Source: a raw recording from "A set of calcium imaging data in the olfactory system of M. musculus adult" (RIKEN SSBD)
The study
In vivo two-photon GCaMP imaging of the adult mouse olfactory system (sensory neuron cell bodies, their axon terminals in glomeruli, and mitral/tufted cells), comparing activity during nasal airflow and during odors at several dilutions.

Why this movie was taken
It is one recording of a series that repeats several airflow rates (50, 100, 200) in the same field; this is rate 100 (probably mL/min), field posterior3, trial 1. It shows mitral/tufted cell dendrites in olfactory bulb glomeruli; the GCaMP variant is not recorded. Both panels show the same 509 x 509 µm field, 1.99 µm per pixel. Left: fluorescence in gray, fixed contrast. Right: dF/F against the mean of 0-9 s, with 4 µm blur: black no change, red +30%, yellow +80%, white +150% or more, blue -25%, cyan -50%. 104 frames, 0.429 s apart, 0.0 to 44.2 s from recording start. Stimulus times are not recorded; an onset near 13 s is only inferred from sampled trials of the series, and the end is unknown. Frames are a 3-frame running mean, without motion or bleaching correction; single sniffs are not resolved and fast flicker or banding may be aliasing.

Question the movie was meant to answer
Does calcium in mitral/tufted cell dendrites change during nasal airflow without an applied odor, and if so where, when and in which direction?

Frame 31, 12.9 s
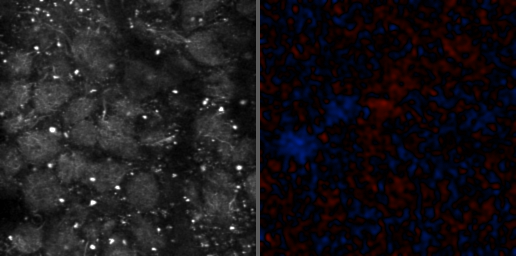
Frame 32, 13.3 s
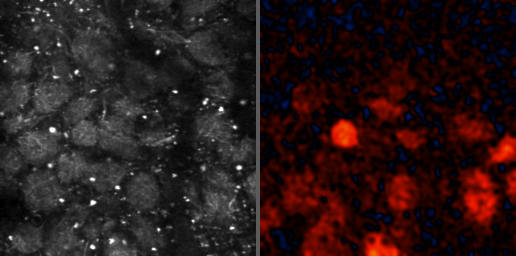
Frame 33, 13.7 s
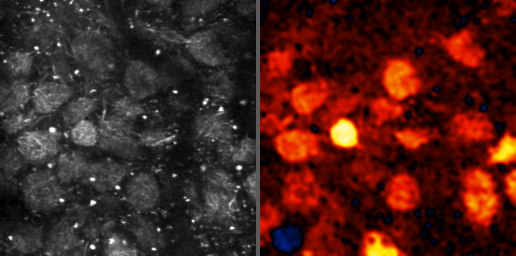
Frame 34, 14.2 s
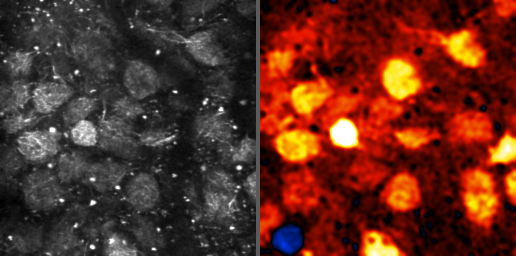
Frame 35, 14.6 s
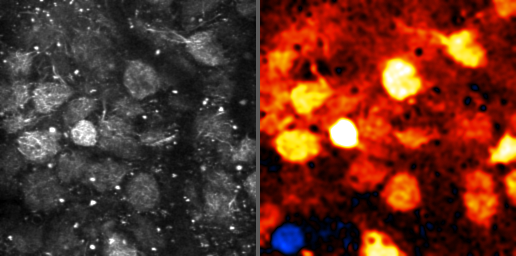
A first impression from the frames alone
Much of the early/late recruitment order could be raster-scan timing, but one pair on similar scan lines still differs. At 13.3 s the raised glomeruli lie mostly in the middle and lower field, while the upper field is nearly unchanged; by 13.7 s the upper field has joined. If the frame is scanned from top to bottom over much of 0.43 s, a stimulus arriving mid-frame would produce this gradient without any biological delay, and repeat trials triggered at the same frame phase would reproduce it. The notes do not consider this. The compact round glomerulus is near +35% at 13.3 s, whereas the lower left-central glomerulus, at a similar or slightly later height in the scan, is still silent there and strong at 13.7 s. Scan timing would not easily explain that difference. The lower-left glomerulus also starts down later than the bottom-edge glomerulus on similar lines starts up.

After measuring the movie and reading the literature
Top-to-bottom response order is mostly scan timing
When air enters the mouse's nose, the lower part of the picture appears to respond before the upper part, probably mainly because the microscope draws each picture line by line over about 0.4 s, and the pair of glomeruli offered as an exception differs much less than it seems.

When air starts to flow, most glomeruli in this field brighten, and the lower half seems to lead. Frame 32 shows rises only in the middle and lower field; frame 33 shows the rest. The first reader suspected the scan and was probably right, but line times, a rotated axis and a jittered stimulus are unavailable, so row and anatomy cannot be fully separated here.

Removing the 3-frame average sharpens the gradient. Of 28 excited glomeruli, in each of six movies 8 of 8 above row 65 hold under 15% of their response in the first raw frame, and 4 of 4 below row 180 hold over 40%. Onset follows row (r = -0.92, -1.52 frames per field height) and not column (r = -0.10). Simulated simultaneous onsets give about -1.0 with scanning and 0 without. Diffuse fluctuations outside the evoked response lag by 0.9 frames per height (95% 0.6-1.3); a full-frame scan predicts 1. Motion through onset is under half a pixel.

Some results pull the other way. The evoked slope is steeper than -1, a lag of 1.5 frames fits better than 1, and 10 of 28 glomeruli still deviate after the 1-frame correction, against 19 before. The fluctuation lag exceeds the column lag only in the late windows, not before the stimulus. The within-glomerulus test was too noisy. A smaller biological gradient may therefore add to the scan.

The proposed exception is weak. The compact glomerulus is at +52% in frame 32 and the left one at +4%, but their peaks are 3.31 and 1.13, and the left one had dipped to -0.09. With identical time course it should have risen 0.18; it rose 0.13. The early ratio is lower in 4 of 6 trials and nearly equal or reversed in 2. A fitted lag of 0.31 frames appears in 6 of 6, but runs from 0.10 to 0.81 with the assumed rise, and a third glomerulus on the same row moves with it. A lag near 0.1 s is possible, not shown. The lower-left suppression is later than the bottom-edge rise in 4 of 6 trials and earlier in 2, so that claim is not shown.

One other pair at right differs early in 6 of 6 movies, 0.98 against 0.58, but the earlier one also decays faster in 6 of 6. At 0.43 s per frame, latency and response shape cannot be separated.

The likely source paper, Iwata et al. 2017, could not be opened. Latency diversity of these cells is known from faster imaging (PMC6597857). What remains is a caution: correct onset order in these full-field movies by row before reading it as biology.

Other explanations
1. A true biological upper/lower latency gradient as main cause: about 15%. It predicts the same row dependence; against it are the near-scan size of the lag, its sign, and the spontaneous lag. As a smaller addition to scanning: about 45%, because the slope exceeds -1.
2. True latency difference in the named pair: about 35%. For: fitted lag 0.31 +/- 0.07 frames (about 0.13 s), positive in 6 of 6, simulated bias below 0.1 frame. Against: it ranges 0.10-0.81 frames with the assumed rise, a third glomerulus on the same row (row 138, column 148) shifts likewise, and the ratio is nearly equal or reversed in 2 of 6.
3. Amplitude, pre-onset dip and kinetics explain the pair: about 65%; 0.18 expected, 0.13 measured.
4. The running mean or colour scale creates the gradient: rejected. A frame average treats all rows alike, and undoing it makes the gradient sharper.
5. Movement: through onset, shifts were at most 0.15 px vertically and 0.4 px horizontally in all 6 movies, too small for this. A focus change was not measured.

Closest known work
Nearest opened: PMC6597857 (passages opened): inhalation-linked mitral/tufted latencies vary and sensory input does not fully explain them; resonant scanning, 15.5 Hz. Same: latency diversity in these cells. Differs: mostly odorant, fast frames; clean-air responses rare.
PMC3610170 (passages opened): mitral/tufted glomerular dynamics, two-photon at 4-8 Hz. Same: slow frames. Differs: no scan-line test in the passages read.
PMC12506969 (passages opened): airflow discrimination in mice; cites Iwata 2017 for glomerulus-specific airflow activity. Differs: interneurons, 10 Hz, no glomerular onset order in the passages read.
PMC7043026 (abstract only): smart line scanning with galvo mirrors; concerns signal quality.
Wu et al. 2017 (PMC6596515): not in the open collection.
That raster frames sample lines at different times is established microscopy knowledge. Left as new: only its size in this dataset, a caution and not a biological finding.

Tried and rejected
Within-glomerulus row and column gradients of the first raw frame: not distinguishable from zero and too noisy to detect the scan effect. Lower-left suppression onset: inconsistent sign. Another candidate for 'lower left-central' at row 172, column 107: onset 31.91 +/- 0.16 frames, not clearly late. Row-normalised continuity across frames: nearly continuous, but normalised by late amplitude that differs by row, so illustrative only. Pre-stimulus fluctuations alone: row and column lags not separable. Undoing the running mean assumes a centred 3-frame kernel and can carry an error of about 0.1 dF/F from its seed frame; fitted onsets used the averaged data with the averaging built into the model. Pixel values are 8-bit display values with gamma undone.

